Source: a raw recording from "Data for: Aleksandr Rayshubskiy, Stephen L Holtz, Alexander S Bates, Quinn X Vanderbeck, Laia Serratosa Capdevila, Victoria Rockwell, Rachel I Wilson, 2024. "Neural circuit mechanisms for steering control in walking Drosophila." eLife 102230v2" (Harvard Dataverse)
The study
The paper concerns neural circuits that control steering in walking flies. This part of the deposit holds 177 two-photon trials of the central complex, from four experimental and four control flies. Puffs, presumably of ATP, were apparently meant to activate P-EN1 neurons through the ATP-gated channel P2X2 while E-PG compass neurons were imaged; controls lack the P-EN1 driver. All of this is inferred from file names.

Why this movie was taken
It is one trial of that collection (experimental fly 23, trial 19), not chosen for what it shows. The living fly is inferred to be tethered on a ball; walking is not shown. Top: green is channel 1, inferred GCaMP6f (brighter when calcium rises); magenta is the red detector, source unknown. Bottom: green dF/F of the same field, black-red-yellow-white for 0 to 1.7, relative to each pixel's 20th percentile. 250 frames, 0.2421 s each, 0 to 60.5 s. Inferred puffs: 6.9, 16.2, 23.4, 38.7, 48.7, 60.2 s. Each frame averages 3 volumes of 16 planes, so depths overlap; smoothed, no motion correction, so movement can alter dF/F. Neuropil, orientation and pixel size are not given.

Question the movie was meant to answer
Does the green signal change during the trial, where in the field, and is any change related in time to the puffs?

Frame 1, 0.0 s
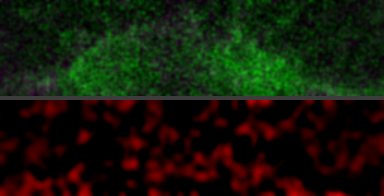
The neurons imaged here are presumably E-PG compass cells expressing GCaMP6f, which brightens as calcium rises with their firing. From other work, each E-PG takes input in one wedge of the ring-shaped ellipsoid body and sends its axon to one glomerulus of the protocerebral bridge (PMC5440168). Recurrent excitation and broad inhibition are thought to hold activity to one bump around the ring, a heading estimate that appears in the bridge as a peak on each side. P-EN1 cells, driven by E-PGs and by turning signals, project back to the ring with an offset and push the bump around as the fly turns. The ATP puffs, the first at about 6.9 s, should open P2X2 in P-EN1 cells and test whether this drive moves the compass.

Before any puff, the E-PG population shows no clear bump. GCaMP fills two broad lobes joined over a dimmer middle. This is probably the ellipsoid body, with its far arc cut off by the field edge, because other flies in this deposit show a fuller ring round the same dim centre. This resting brightness reflects how much indicator and neurite is present as well as calcium. The dF/F is weak and scattered in small patches, inside and outside the lobes, so it is mostly noise; weak, distributed activity cannot be excluded.

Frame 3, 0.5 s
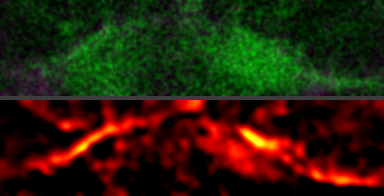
The brain has probably shifted slightly against the imaging volume, and any change in E-PG firing is hard to separate from that. By 0.5 s the strongest dF/F forms thin bands along the upper margins of both lobes and along a narrow strip extending laterally from one of them, while most of the other lobe's interior stays weak. A heading bump should fill a patch of neuropil as neighbouring E-PGs fire together; rims brightening together on both sides are better explained by labelled tissue moving into pixels that are usually dim. The rims also look pale where the red detector contributes, which calcium alone would not explain. A leg or proboscis movement could do this, but the fly's behaviour is not shown.

One lobe's interior did brighten moderately from 0.2 s, before the rims stood out, so a real calcium rise in some E-PGs there remains possible. The first puff is still more than 6 s away, so P2X2 activation of P-EN1 cells is not the cause.

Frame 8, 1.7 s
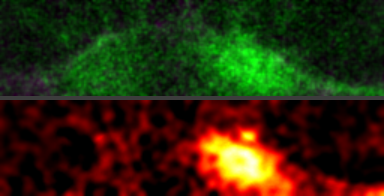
A group of E-PG neurites in one lobe has become strongly active. Between 0.7 and 1.7 s its interior fills in, first as separate patches nearer the midline, then, mostly after 1.2 s, as one broad domain with dF/F near the top of the scale. The GCaMP signal itself brightens there, while the other lobe's interior stays weak. The rim bands on that quieter side fade and are gone by 1.7 s, so the tissue shift is largely over while the interior signal keeps growing. A calcium rise is now the better reading, and the moderate brightening I noted from 0.2 s was probably its start.

Taking about a second, the rise is slower than GCaMP6f's own onset, suggesting firing that builds or a bump moving in. The puff is still 5 s away, so spontaneous input, perhaps from turning, is likelier than P2X2. One-sided activity is what a single heading bump should give in one sector of the ellipsoid body; in the bridge it should appear on both sides.

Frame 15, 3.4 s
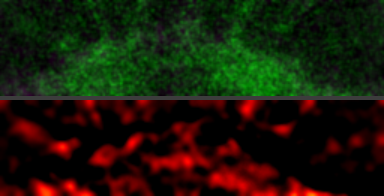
The active E-PG group held its high calcium for under a second more, then its firing probably dropped sharply. GCaMP dF/F stays near the top of the scale from 1.7 to 2.4 s, peaking around 2.2 s, when a thin process rising from the lobe and the lateral strip brighten too, presumably neurites sharing the activity. By 2.9 s only a moderate core remains, and by 3.2 s the lobe is near its pre-event level. GCaMP6f itself takes a few hundred milliseconds to clear, so firing probably fell soon after the 2.4 s frame.

The domain mostly dims in place, and the other lobe never lights up. Activity therefore did not visibly travel across the field, although a bump could have moved to wedges outside it. At 3.4 s the scattered patches are weak, and tissue movement may contribute to them. The first puff is still 3.5 s away, so this is a spontaneous transient that any later puff response must be judged against.

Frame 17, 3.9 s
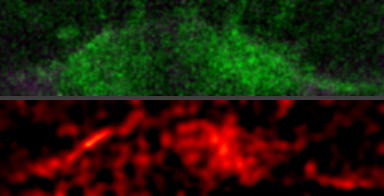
Some E-PG neurites in the previously active lobe have probably raised their calcium again, more weakly than in the first transient. At 3.6 s a connected patch of its interior reaches moderate dF/F, well below the earlier peak, and the thin process rising from the lobe brightens with it. By 3.9 s the signal is weaker and more diffuse, spread toward the midline. A bump drifting among neighbouring E-PGs could do this, but tissue movement may contribute to the change in shape.

The brain is moving here: it swings toward the field's cut-off edge at 3.4 s and back past its usual position by 3.9 s, when a thin band reappears along the upper margin of the quieter lobe, as at 0.5 s. The rise at 3.6 s survives when the lobe is followed through this movement, so it is probably real, though brief. The earlier fall also survives: most of it came before 3.0 s, while the tissue was nearly still. The first puff is still 3 s away, so P2X2 is not involved.

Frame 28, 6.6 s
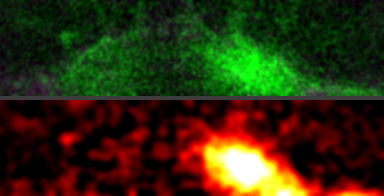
The same E-PG group has entered a second strong calcium transient, and it began before the first inferred puff. After the weak activity of 3.9 s, the lobe subsides to scattered, low dF/F by 4.9 s, holds a modest patch at 5.3 to 5.6 s, then climbs steeply. By 6.1 s its core is clearly elevated, and by 6.6 s it reaches the top of the scale, with activity extending laterally into the strip, presumably connected neurites. GCaMP brightens in place while the other lobe stays weak and even looks dimmer than at 3.9 s, so bulk movement is an unlikely cause. Recurrent excitation with broad inhibition could produce this contrast, though lower firing in the quieter lobe is not established.

The climb starts about 0.8 s before 6.9 s, so P2X2 activation of P-EN1 is not its likely trigger unless the puff timing is off. Spontaneous or turning-related input fits better. The puff will therefore reach an already active E-PG population, and continued brightening alone would not show a response.

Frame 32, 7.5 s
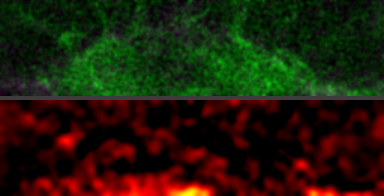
The active E-PG group loses its high calcium across the first inferred puff. The lobe's saturated dF/F core has already shrunk a little at 6.8 s, just before 6.9 s, so some decline may have begun beforehand. Calcium is still high at 7.0 s, is moderate at 7.3 s and is near baseline by 7.5 s, when the two lobes' GCaMP looks similar. The first transient took about a second to fall from a similar level, against half a second here. Spontaneous termination is therefore possible, but the puff may have hastened the fall.

At 7.5 s a band of elevated dF/F stands out at the field's cut-off edge, beneath the quieter lobe and strongest near the midline. P-EN1 input shifting the bump to other E-PGs could produce this, and the timing, about 0.6 s after the puff, is suggestive. The tissue does move around the puff, by about a twentieth of the field's height at 7.0 to 7.3 s, but toward the cut-off edge, which should carry neuropil out of view rather than in. By 7.5 s it has largely recovered. Movement within the plane is therefore a poor explanation, though a change in depth remains possible. One frame cannot show whether the new activity lasts.

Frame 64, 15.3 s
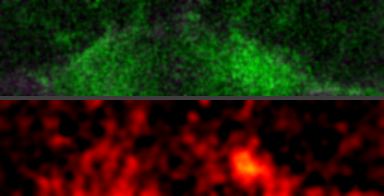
The E-PG population moves its activity from the midline site to the previously quiet lobe and back, the first sign here that the two lobes can take turns. The edge band I questioned is no flicker: it is strongest near the midline at 7.8 s, stays clear to about 9.7 s and fades to weak, scattered dF/F by 11.4 s. Thin rims on both lobes at 8.5 to 8.7 s mark a small tissue shift, but the band is stronger before it and outlasts it.

From 11.9 s the quiet lobe's interior fills, and by 12.2 to 12.6 s it has high calcium along the field edge, while the other lobe is at or below its baseline. By 13.6 to 13.9 s the edge signal has faded and its peak lies at the midline site again; by 15.1 to 15.3 s the originally active lobe has regained a compact core. A heading bump passing through neighbouring wedges of the ring would explain this order, with the midline site lying between the lobes, though part of the path is outside the field. The tissue is almost still from 11.9 to 15.3 s, so movement does not explain it.

The switch begins 5 s after the puff, and the return precedes the 16.2 s puff, so neither is clearly tied to P-EN1 activation.

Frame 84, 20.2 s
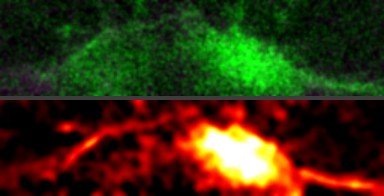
The E-PG population again loses its activity just after a puff, this time while a separate group becomes active. The originally active lobe is moderately elevated at 16.0 s and strong at 16.3 s, as the puff arrives. By 16.5 s, 0.3 s after the inferred puff, it is fading and dF/F has risen near the midline at the field's cut-off edge. By 16.8 to 17.0 s the lobe is at or below baseline and the midline patch is high and compact. The first puff had a similar sequel, so P-EN1 drive displacing the bump gains support. The tissue hardly moves within the plane during this switch, which leaves only a depth change as an artefact. Spontaneous switching occurs too, and no path between the sites is seen.

The patch weakens by 17.7 s and is gone by 18.5 s, perhaps because activity left the field. By 19.4 s the original lobe is saturated, and at 20.2 s its domain is larger, with GCaMP brightening in place. Coming 3 s after the puff, this probably reflects the compass returning through recurrent, turning or sensory input. Thin bands on the quiet lobe's margin and the lateral strip at 20.2 s suggest some added displacement.

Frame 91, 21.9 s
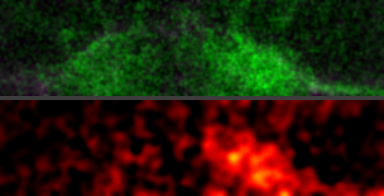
The same E-PG group winds down its strong activity in steps, with no puff to explain the fall. Its calcium stays saturated until 20.7 s and drops sharply by 20.9 s. A smaller core then persists at 21.4 and 21.6 s, leaving only moderate, patchy dF/F by 21.9 s. The last puff was over 5 s earlier and the next is 1.5 s away, so losing activity does not require P-EN1 drive. That weakens any reading of the post-puff falls on their own, although this decline takes about 2 s, whereas the lobe emptied within about half a second after each of the first two puffs.

The surviving core lies more lateral and nearer the field edge than the saturated domain did, as if medial E-PGs fell silent first. A bump drifting into neighbouring wedges could do this. Medial signal partly returns at 21.9 s, so the drift is not steady. Rim bands come and go between frames (present at 20.7 and 21.6 s, largely absent at 20.9 and 21.9 s), probably from brief movements toward or away from the edge; these have almost no sideways component, so they do not explain the lateral move. The other lobe's interior stays weak, so no handover is visible.

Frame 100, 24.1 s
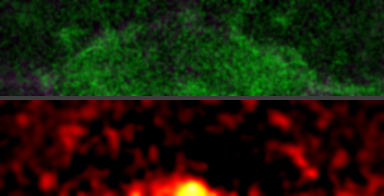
The E-PG population moves its activity to the midline site again, just after the third inferred puff. The lateral group had wound down to near baseline by 22.8 s, then partly recovered to moderate calcium at 23.3 to 23.6 s, around the 23.4 s puff. By 23.8 s that recovery has faded and elevated dF/F appears near the midline at the field's cut-off edge. At 24.1 s this patch is close to saturation and GCaMP brightens there, while much of the original lobe's interior is below its baseline.

All three puffs have now been followed, within about 0.3 to 0.6 s, by a clear rise near this edge. P-EN1 excitation probably recruits E-PGs there, with broad inhibition silencing the others. Tissue pushed by each puff is a weak alternative: within the plane the brain stays almost still through this switch and the second one, and at the first puff it moved toward the edge. A depth change cannot be excluded. The streak along the active lobe's outer margin appears without matching displacement, so it may be an E-PG process carrying calcium. No intermediate path is visible.

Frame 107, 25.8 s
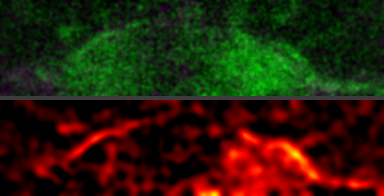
The E-PG population holds its activity near the midline for about a second after the third puff, then returns it to the original lobe. The midline patch saturates and widens along the field's cut-off edge from 24.3 to 24.5 s, partly beneath the quieter lobe, then shrinks at 24.8 s. By 25.3 s it is only moderate, while the original lobe's interior has climbed from below baseline; that rise continues to 25.8 s and GCaMP brightens there.

As P-EN1 drive fades, recurrent excitation, turning or sensory input could restore the earlier heading, as I suggested after the second puff. Here a remnant of the patch lies closer to the original lobe at 25.8 s, hinting that the bump slides through neighbouring E-PGs, though most of the path may lie outside the field.

Rims along both lobes strengthen by 25.8 s, indicating tissue displacement, but the interior had already risen at 25.3 s, when they were weaker. Displacement alone is therefore a poor explanation for the return.

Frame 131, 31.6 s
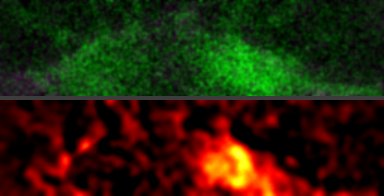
The E-PG group in the originally active lobe fires in two further strong bouts without a puff. The recovery that followed the third puff is brief: by 26.7 s the lobe is near baseline, so my idea that the compass returned to a stable earlier heading now looks too strong. Calcium builds weakly by 27.7 s, reaches a strong core at 28.7 s, fades by 29.6 s and is near baseline at 30.6 s, before GCaMP brightens strongly again at 31.6 s. Neither bout reaches the saturated level of 20.2 s. With the nearest puffs at 23.4 and 38.7 s, turning or other spontaneous input is the likelier cause.

During the lulls no other group in view becomes strongly active, so the bump either left the field or weakened. The midline edge shows only a weak remnant at 26.7 s and nothing comparable at 30.6 s, which modestly supports linking its strong activation to puffs.

The 31.6 s core lies more medial than that at 28.7 s. The tissue has slipped in that direction at 31.6 s, but by only a small part of the difference, so recruitment of neighbouring E-PGs probably explains most of it.

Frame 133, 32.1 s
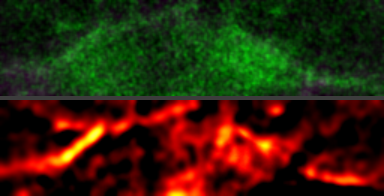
The E-PG group in the original lobe is probably losing calcium while the brain shifts, so its apparent shape changes with the movement. Its core is still broad and near the top of the scale at 31.8 s, but by 32.1 s only moderate patches remain, though GCaMP there is still brighter than in the other lobe. The tissue slips sideways at 31.8 s and by 32.1 s has lifted by about a tenth of the field's height, among the largest displacements so far. In the same frame thin bands light up along the quieter lobe's upper margin, the active lobe's margin and the lateral strip, as labelled tissue enters dim surroundings. Following the lobe through the shift still leaves its calcium roughly halved within 0.24 s, which is fast for GCaMP6f, so a change in depth may add to it.

A patch near the midline at the cut-off edge also becomes strong, 8.7 s after the last puff. The lift probably carries this neuropil in from outside the field. A nearly equal lift at 0.5 s brought in no such patch, however, so the E-PGs just beyond the edge are probably active now as well. Activity at this site therefore does not require P-EN1 drive, which weakens the puff link somewhat. The post-puff patch at 24.1 to 24.5 s was brighter and appeared in nearly still tissue.

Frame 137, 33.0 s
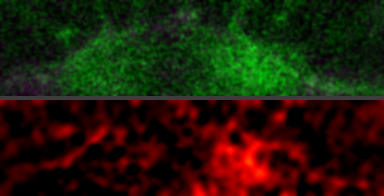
The E-PG group in the original lobe has probably lowered its firing and then partly recovered, during a tissue shift that distorts both steps. From 32.3 to 32.6 s much of the lobe's interior falls to or below baseline and its GCaMP becomes nearly as dim as its partner's, while rims stay bright on both lobes. Displacement within the plane should have left a bright patch somewhere nearby, so a real calcium fall is likely, though a shift in depth could also hide active neurites. Moderate dF/F returns medially at 32.8 s and extends laterally and toward the field edge by 33.0 s, as the rims fade. The lobe therefore regains calcium well below its 31.8 s level.

The midline patch does not persist as the post-puff one did: it shrinks at 32.3 s and is weak by 32.6 s. It fades before the rims do, so brief E-PG activity there remains possible, but a sustained handover is not supported. The next puff is over 5 s away.

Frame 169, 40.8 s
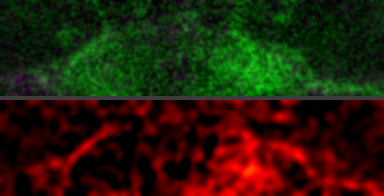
The E-PG population repeats its post-puff switch to the midline site, this time from a bout that was already winding down. The original lobe first falls to or below baseline by 34.3 s and stays quiet at 35.7 s, with no strong midline patch. At 36.9 s darkened upper margins and a bright strip along the field edge mark a tissue shift toward that edge. By 37.7 s the lobe has a strong core and brighter GCaMP, but this peak is brief: calcium is moderate at 38.4 s and modest at 38.6 to 38.9 s, around the 38.7 s puff.

By 39.1 s the lobe is near baseline, and from 39.4 to 40.3 s its interior lies below it, while a moderate-to-strong patch builds near the midline at the cut-off edge with the tissue almost still. Four puffs out of four now precede signal near this edge within 0.7 s, strengthening the case for P-EN1 drive recruiting E-PGs there while inhibition silences the others. Because the lobe was already falling, its loss of calcium is weaker evidence here than the midline rise.

By 40.8 s the original lobe has regained moderate calcium, about 2 s after the puff, as after the third. Thin rims are visible, but displacement is slight, so this return is probably real.

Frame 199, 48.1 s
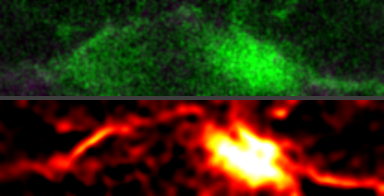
The E-PG group in the original lobe keeps the activity for most of the inter-puff interval, waning and then surging abruptly before the fifth puff. Its core is strong by 42.0 s and the tissue is nearly still, so the return after the fourth puff was real. Calcium stays high at 43.2 s, is moderate by 44.5 s and persists as a weaker patch to 46.9 s, then dips close to baseline at 47.4 s. Between 47.6 and 47.9 s it jumps from weak to saturated within one frame interval, and at 48.1 s the lobe is broadly saturated and its GCaMP brightens in place.

Recurrent excitation probably holds the bump here while turning or other input varies its strength; so sudden a rise suggests a burst of firing or a bump swinging in rather than slow build-up. The surge precedes the 48.7 s puff, so P-EN1 activation did not cause it. The brain lifts from about 47.1 to 48.4 s, brightening the rims on the quieter lobe and the lateral strip, perhaps from a movement accompanying the surge. The lift is largest before the surge, and the jump remains when the lobe is followed through it.

The midline site never becomes strongly active in this stretch, modestly supporting the puff link. The fifth puff now tests whether it can displace a very strong bump.

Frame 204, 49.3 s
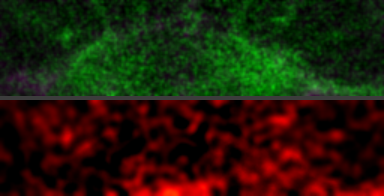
The E-PG population gives up its strong activity just after the fifth inferred puff, with the best-resolved timing so far. The original lobe's saturated area shrinks by 48.4 s, but a strong core persists at 48.8 s, 0.1 s after the puff. That core is clearly weaker at 49.1 s and near baseline by 49.3 s. Calcium begins to rise near the midline at the cut-off edge while the core is still fading, and reaches a moderate level there by 49.3 s.

This order fits P-EN1 drive recruiting E-PGs at the midline site while inhibition silences the others. The overlap, with no signal seen travelling between the sites, looks more like a handover than a slide, though the path may lie outside the field. All five puffs have now been followed by signal here.

The rims faded by 48.6 s while the core stayed strong, so the surge was real. They remain weak through the switch, which argues against sideways displacement, but the final drop is fast for GCaMP6f, so a depth shift may add to it.

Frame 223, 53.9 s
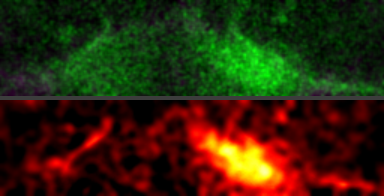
The E-PG population completes its handover after the fifth puff, then takes longer than before to return. By 49.8 to 50.1 s the midline group at the cut-off edge has strong calcium while the original lobe's interior lies below baseline, as expected if P-EN1 drive recruits one group and inhibition silences the other. The patch is weak by 50.8 s and only a small remnant remains at 51.5 s, with no other strong group in view, so the bump probably weakened or left the field.

The original lobe regains modest calcium by 52.5 s, is strong at 53.2 s and near the top of the scale from 53.5 to 53.9 s, over 4 s after the puff against about 2 s after the third and fourth. The rise starts inside the lobe and broadens toward the midline, with no visible slide from the midline site, so recurrent or turning input probably rebuilt it.

A streak along the lobe's outer margin at 49.8 to 50.8 s, like those after earlier puffs, appears while the tissue is almost still within the plane. It is therefore more likely a labelled process carrying calcium, or a slight depth change, than sideways displacement. Rims and lateral strip brighten again at 53.9 s, after the surge began.

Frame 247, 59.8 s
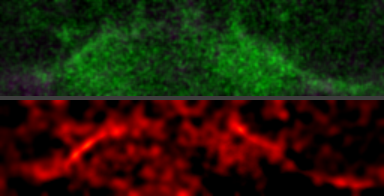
The E-PG group in the original lobe sustains a bout of about 3 s, among its longest, then winds down in steps before the sixth puff. Calcium is near the top of the scale from 53.5 to 54.9 s, then saturates from 55.2 to 55.6 s, when the active domain is broadest. The rims and lateral strip are nearly absent then, so this is real activity, probably held up by recurrent excitation. The fall from 55.9 s to moderate dF/F at 56.9 s comes over 7 s after the last puff, so P-EN1 drive is an unlikely cause. The tissue slips sideways and then lifts at 56.4 to 57.1 s, brightening the rims and the process rising from the lobe and distorting the active domain's outline. A moderate core survives to 58.8 s, with few rims.

The core flares once more at 59.3 s, to strong calcium, and collapses within half a second without a puff. By 59.8 s only weak signal remains inside the lobe, while thin bands line both lobes, indicating another tissue shift. Weak patches also appear near the midline at the cut-off edge, 0.4 s before the 60.2 s puff. Later signal there would therefore not be clearly puff-driven, and the recording ends too soon to test a handover.

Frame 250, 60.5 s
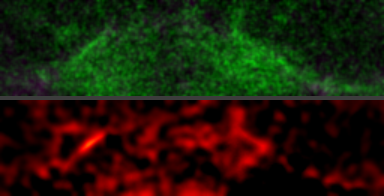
The E-PG population enters the sixth inferred puff without a strong bump, and the recording ends before any handover could develop. In the original lobe, a moderate calcium patch appears medially at 60.3 s, about when the puff arrives, and disperses by 60.5 s. One frame is too brief to call a puff response, and the persistent rim on the quieter lobe means tissue shift may contribute. Near the midline, weak-to-moderate dF/F lines the cut-off edge at 60.5 s, having been near baseline one frame before while the tissue held the same position. This could be the start of E-PG recruitment by P-EN1 drive, since earlier responses began within about half a second, but weak signal also appeared there at 59.8 s, before the puff.

Across the trial, then, five puffs were followed by midline activity and loss of activity in the original lobe, while that lobe's strong surges arose independently. This fits P-EN1 input displacing the compass bump. Displacement within the plane was slight at the last four switches and ran the wrong way at the first, so it is a poor explanation, although a depth shift remains possible. Control flies that carry P2X2 without the P-EN1 driver are the needed comparison.

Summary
E-PG compass neurons are thought to hold one activity bump through recurrent excitation and broad inhibition, while P-EN1 input moves it. The two lobes filled by the presumed GCaMP6f are probably parts of the ellipsoid body ring, whose far arc is cut off by the field. At rest no clear bump was visible. One lobe then surged repeatedly without a puff to start it: 1.7 to 2.4 s, 6.1 to 7.0 s, 19.2 to 21.6 s, 28.7 s, 31.6 s, 37.7 s, 47.9 to 48.8 s and 53.2 to 55.9 s. Its partner filled strongly only from about 11.9 to 13.1 s.

After each of the first five puffs, this lobe lost calcium and signal appeared at the field's cut-off edge, near the midline or beneath the quieter lobe (7.5, 16.5, 23.8, 39.4 and 49.1 s, lasting about 1 to 2 s or more). The lobe later recovered, within about 2 s after the third and fourth puffs but over 4 s after the fifth. P-EN1 drive displacing the bump fits this. The sixth puff came too late to judge.

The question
The movie answers largely, for one trial. The green signal clearly changes, mostly inside one lobe (6.6 s) and at the midline edge (24.1 s). The lobe's surges are not puff-locked, and several began just before a puff. The midline rise is related to the puffs: it followed all five testable ones within about 0.3 to 0.7 s, best seen at 16.3 to 17.0 s, 23.6 to 24.5 s and 48.8 to 50.1 s. In-plane displacement was slight during the last four switches and ran the wrong way at the first, so it does not explain them; a depth change cannot be excluded. The link is not exclusive. Signal reached this site without a puff at 13.6 s, and at 32.1 s when the brain lifted. The lobe also fell spontaneously (2.9, 20.9, 56.9 and 59.8 s), and before the fourth puff it was already falling. Two experimental trials from other flies also show sectors of the ring lighting up soon after puffs. Of two control trials without the P-EN1 driver, one shows no repeated puff-locked switch over ten puffs, its one strong bout starting before a puff; the other shows too little activity to judge. Puff times are inferred, so P-EN1 causation is well supported but not proved here.

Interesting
First, the midline group rose while the original core was still fading (48.8 to 49.3 s), so P-EN1 drive may make the bump jump. Without a puff, activity passed from the quiet lobe to the midline site to the original lobe (12.6 to 15.3 s), and after the third puff it crept back along the edge (25.3 to 26.0 s), more like a slide. Confidence is low to moderate, because part of the path lies outside the field. Faster imaging of the whole ring, with motion correction, would test it.

Second, activity kept returning to the same lobe, after puffs and after spontaneous lulls. A stable sensory cue, a behavioural habit or uneven circuit excitability could favour those E-PGs. The recurrence is clear, but its cause is not. Recording walking, and rotating or removing visual cues, would separate these.

Third, no strong group was visible during some lulls (30.6 and 51.5 s). The bump may have weakened or left the field. I cannot choose between these. Imaging all E-PG wedges would show whether total activity falls, and tracking the fly's movement would show whether lulls coincide with standing still.

